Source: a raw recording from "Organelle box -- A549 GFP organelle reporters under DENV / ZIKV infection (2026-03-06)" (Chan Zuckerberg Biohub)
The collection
Live A549 human lung adenocarcinoma cells, each well carrying one GFP-tagged organelle marker, were imaged in 3D every 6 h on a spinning-disk confocal, in two uninfected wells, one Dengue-virus well and one Zika-virus well per marker. For this marker there are 18 uninfected, 9 Dengue and 9 Zika fields.

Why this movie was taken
It is one uninfected control field (well B5), for comparison with infected wells; nobody chose it for what it shows. Left, grey: GFP-tagged ATP1B3, a plasma-membrane marker, as a maximum projection that may not span the full cell depth (gamma 0.7, fixed contrast; the brightest parts can saturate). Right, grey: label-free phase of the same field, one plane, reconstructed from brightfield. No nuclear or infection channel is shown. Scale 0.353 µm per pixel. Four frames, at 0, 6, 12 and 18 h after the first; filming began a few hours after virus was added to the infected wells. Cells can move, divide or detach unseen between frames. Bleaching, drift and focus are uncorrected, and fields of one well may overlap.

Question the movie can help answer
In uninfected cells, what do the ATP1B3-GFP distribution and brightness, cell shape and cell coverage look like at each time point, and do they change over 18 h?

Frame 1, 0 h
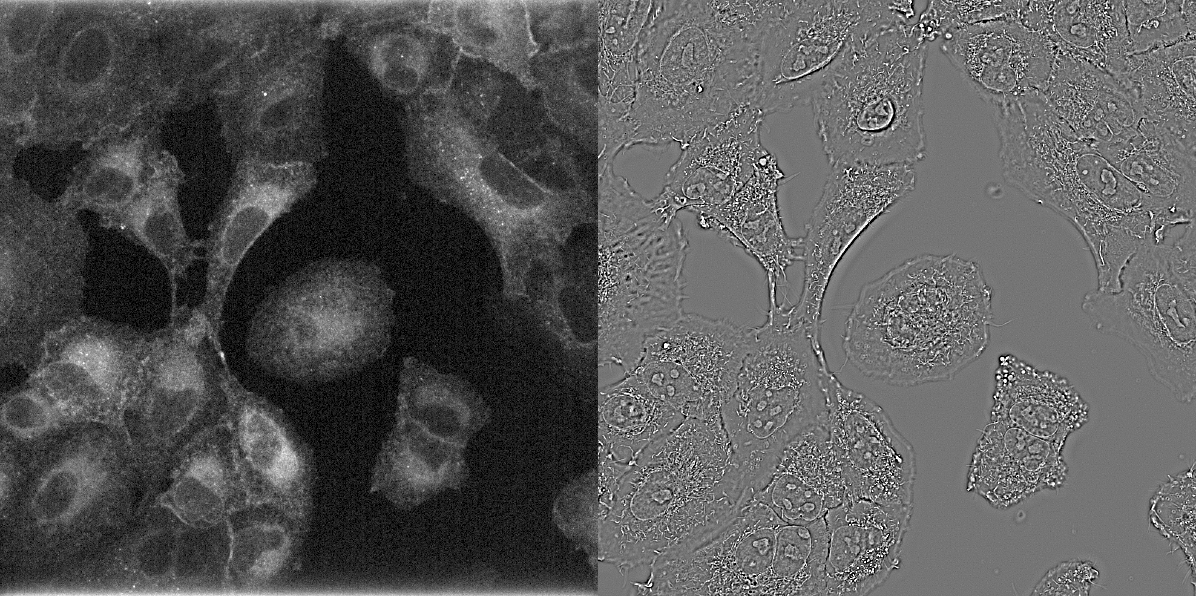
These A549 lung carcinoma cells carry GFP on ATP1B3, the β3 subunit of the Na⁺/K⁺-ATPase. From other work, β subunits pair with the catalytic α subunit in the ER, and only the pair leaves through the Golgi for the plasma membrane [PMC8192048], where it exports three Na⁺ for every two K⁺ imported. The β1 and β2 isoforms also act as cell-cell adhesion molecules [PMC12040271]; whether β3 does is less clear. This uninfected well gives the baseline for marker distribution, cell shape and coverage over 18 h, against which flavivirus effects can be judged.

The cells are well spread and form islands around a broad cell-free area that, with smaller gaps, takes up about 30% of the field, so the culture is subconfluent and has room to migrate and grow. A broad oval cell sits alone in the gap, its nucleus largely hidden under marker. Nucleoli and granular cytoplasm are visible in phase, and no cell is clearly rounded for division or death. ATP1B3 lines some cell contacts, free edges and the thin processes bridging neighbours, as expected of surface protein. Much signal also lies beside the nuclei, with a faint rim around some, probably pump subunits in the ER and Golgi; scattered puncta may be endosomes or other carriers. Projection adds upper and lower membrane to this haze, so not all of it is internal. Nuclei exclude the marker, and brightness varies between neighbours, probably reflecting differences in expression and cell thickness.

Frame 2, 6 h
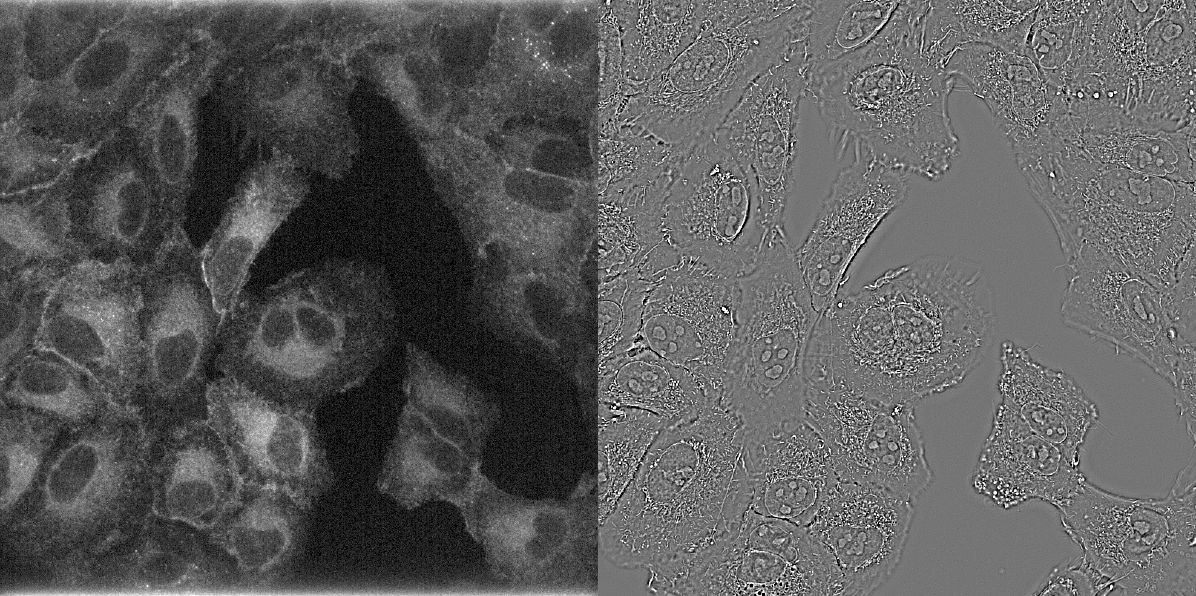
The cells are migrating and spreading into free space, and the cell-free share of the field falls from about 30% to 20%. Those on the left have closed most of the gaps between them, the large central cell now meets that island, and the isolated pair has gained contact with a neighbour. Contacts are also remodelled: the broad cell above the elongated cell shifts toward the main gap and draws in its rear edge, leaving thin, probably retraction, fibres. The two cells still touch, but along a border roughly half as long. The elongated cell's long tail has shortened, presumably by actomyosin contraction and adhesion release. The wide gap persists, so the culture is still subconfluent.

ATP1B3 sharply lines the elongated cell's rear flank and several contacts in the left island. Accumulating pump is possible, but upright, apposed membranes or a different projection depth would look similar; across the field, marker-lined edges become more extensive rather than brighter. Perinuclear signal remains strong, without an obvious overall brightness change. The central cell now shows two nuclei, each with a marker rim; it may already have been binucleate when its nuclei were obscured at 0 h, or have failed cytokinesis since. No cell death is evident.

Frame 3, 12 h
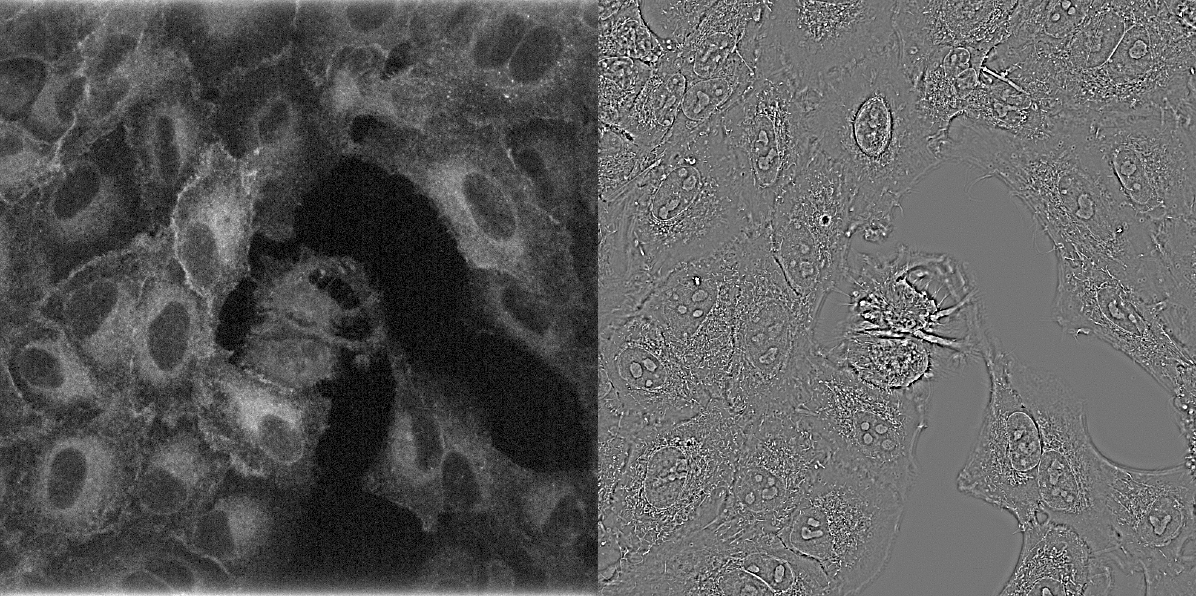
The large binucleate cell has drawn in its broad sheet and is now two compact bodies separated by a cleft, with ruffled, folded margins and cell-free openings in the remaining sheet. This could be late cytokinesis or early respreading after division; rounding was not caught and no chromosomes are labelled. Two nuclei need not block mitosis: in other work most binucleated cancer cells still entered it [PMC3208627]. Contraction from stress or early death is an alternative. ATP1B3 is fairly even over both bodies, without the earlier clear nuclear exclusion or perinuclear concentration. Post-mitotic Golgi and nuclear-envelope reassembly could explain this, as could folded surface membrane projected over the nuclei. At the head of the gap, another cell shows a refractile fold beside small nuclei where one large nuclear area lay at 6 h, possibly a second recent division.

Elsewhere, migration and spreading continue. The elongated cell has broadened and gained a long left-hand contact lined by ATP1B3, while keeping its contact with the broad cell above; together they close the gap to the left island. The lower pair has flattened and extended toward the centre, where a thin process meets the compact bodies' fringe and begins to divide the main gap. About 16% of the field remains free. Other cells keep their perinuclear marker without a clear overall brightness change.

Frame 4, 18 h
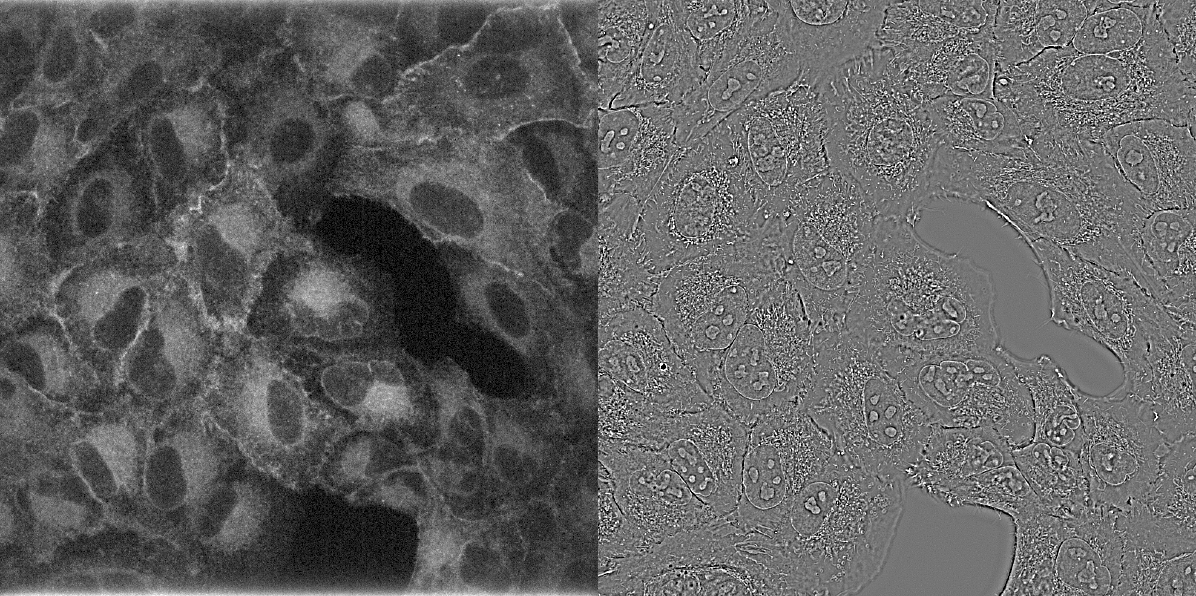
The two compact bodies have respread as separate cells, which strongly favours division at 12 h over stress or death. Both now have irregular nuclei: the upper nucleus is lobed or fragmented, and the lower cell has two unequal nuclear compartments, each rimmed by ATP1B3. A binucleate mother entering mitosis with extra chromosomes and centrosomes could missegregate them this way; in other cells, binucleates divide with multipolar spindles or nondisjunction [PMC5355243]. No chromosomes or spindle are labelled here. ATP1B3 has again concentrated into a bright patch beside each nucleus, fitting reassembly of the Golgi and ER after mitosis.

These daughters and the advancing lower cells now bridge the main gap broadly, leaving two smaller cell-free areas, about 6% of the field. Where the flattened lower pair lay, four small cells sit in two adjacent couples, their nuclei about two-thirds the area of the pair's; both cells of the pair have probably divided unseen, although arriving neighbours cannot be excluded. ATP1B3 lines more contacts than before and the edge of the large upper-right cell, while perinuclear signal persists. Mean signal over cells is about 20% above 0 h, but the brightest areas are no brighter: thin, dim sheets have given way to denser cells, so this need not mean more pump per cell. Over 18 h, this uninfected baseline is therefore rising coverage with divisions and changing contacts, but a broadly stable marker pattern.

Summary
A549 cells use the Na⁺/K⁺-ATPase to maintain their sodium and potassium gradients. From other work, β subunits assemble with α in the ER and accompany it through the Golgi to the surface. At 0 h, spread cells form islands around a broad free area, with ATP1B3 at some contacts and edges and strongly beside nuclei. By 6 h, cells migrate and spread into gaps. The elongated cell and its upper neighbour keep a shortened contact as that neighbour shifts, and a large central cell shows two nuclei. By 12 h, the elongated cell has gained a marker-lined contact with the left island, and two compact, ruffled bodies occupy the binucleate cell's place. By 18 h, these have respread as two cells with irregular nuclei and renewed juxtanuclear ATP1B3, which favours division, although mitosis itself was not caught. Four small cells where the lower pair lay suggest further divisions. Migration, spreading and probably proliferation leave two smaller gaps, while most cells keep the same marker pattern.

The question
The movie answers this partly. Coverage clearly rises: the cell-free share of the field is about 30, 20, 16 and 6% at 0, 6, 12 and 18 h. Two other uninfected fields also fill in. Cells remain mostly flat and spread but change outline and contacts; the compact pair at 12 h is the main exception. ATP1B3 combines strong perinuclear signal, mostly excluded nuclei and uneven contact or edge signal at every time, and more edges are lined as cells meet. Mean signal over cells is nearly steady to 12 h and about 20% above the start at 18 h, while the brightest areas do not brighten; the other two controls rise by about 7 and 20%. Crowding of thin cells could explain this, and focus, bleaching and projection depth limit comparison. Surface and internal pools cannot be separated, and one field cannot represent all controls.

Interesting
1. The binucleate cell at 6 h apparently yields two cells with lobed or multiple nuclear compartments by 18 h. This could be multipolar or faulty segregation after tetraploidy, as seen in other binucleate cells [PMC5355243]. I am fairly confident of division, but only moderately of missegregation. Imaging labelled chromatin, tubulin and centrosomes every few minutes would test it.

2. Much ATP1B3 stays beside nuclei throughout. Tagged β3 may exceed available α subunit and wait in the ER, as overexpressed β1 partly does [PMC11242325], or this may be normal trafficking. Perinuclear enrichment is clear; its cause is uncertain. Co-staining ER, Golgi and α1, surface labelling, and raising α1 expression would help.

3. Marker-lined edges, including some nuclear rims, roughly double in total length over 18 h while covered area grows by only a third, yet the lines do not grow sharper on average. Pump may be stabilised at new contacts, perhaps by adhesion, though this is established for β1 and β2 rather than β3, or upright paired membranes may simply project more brightly. Confidence is low. Compare ATP1B3 with a neutral membrane marker in z-stacks at matched density, and measure contact turnover by FRAP.

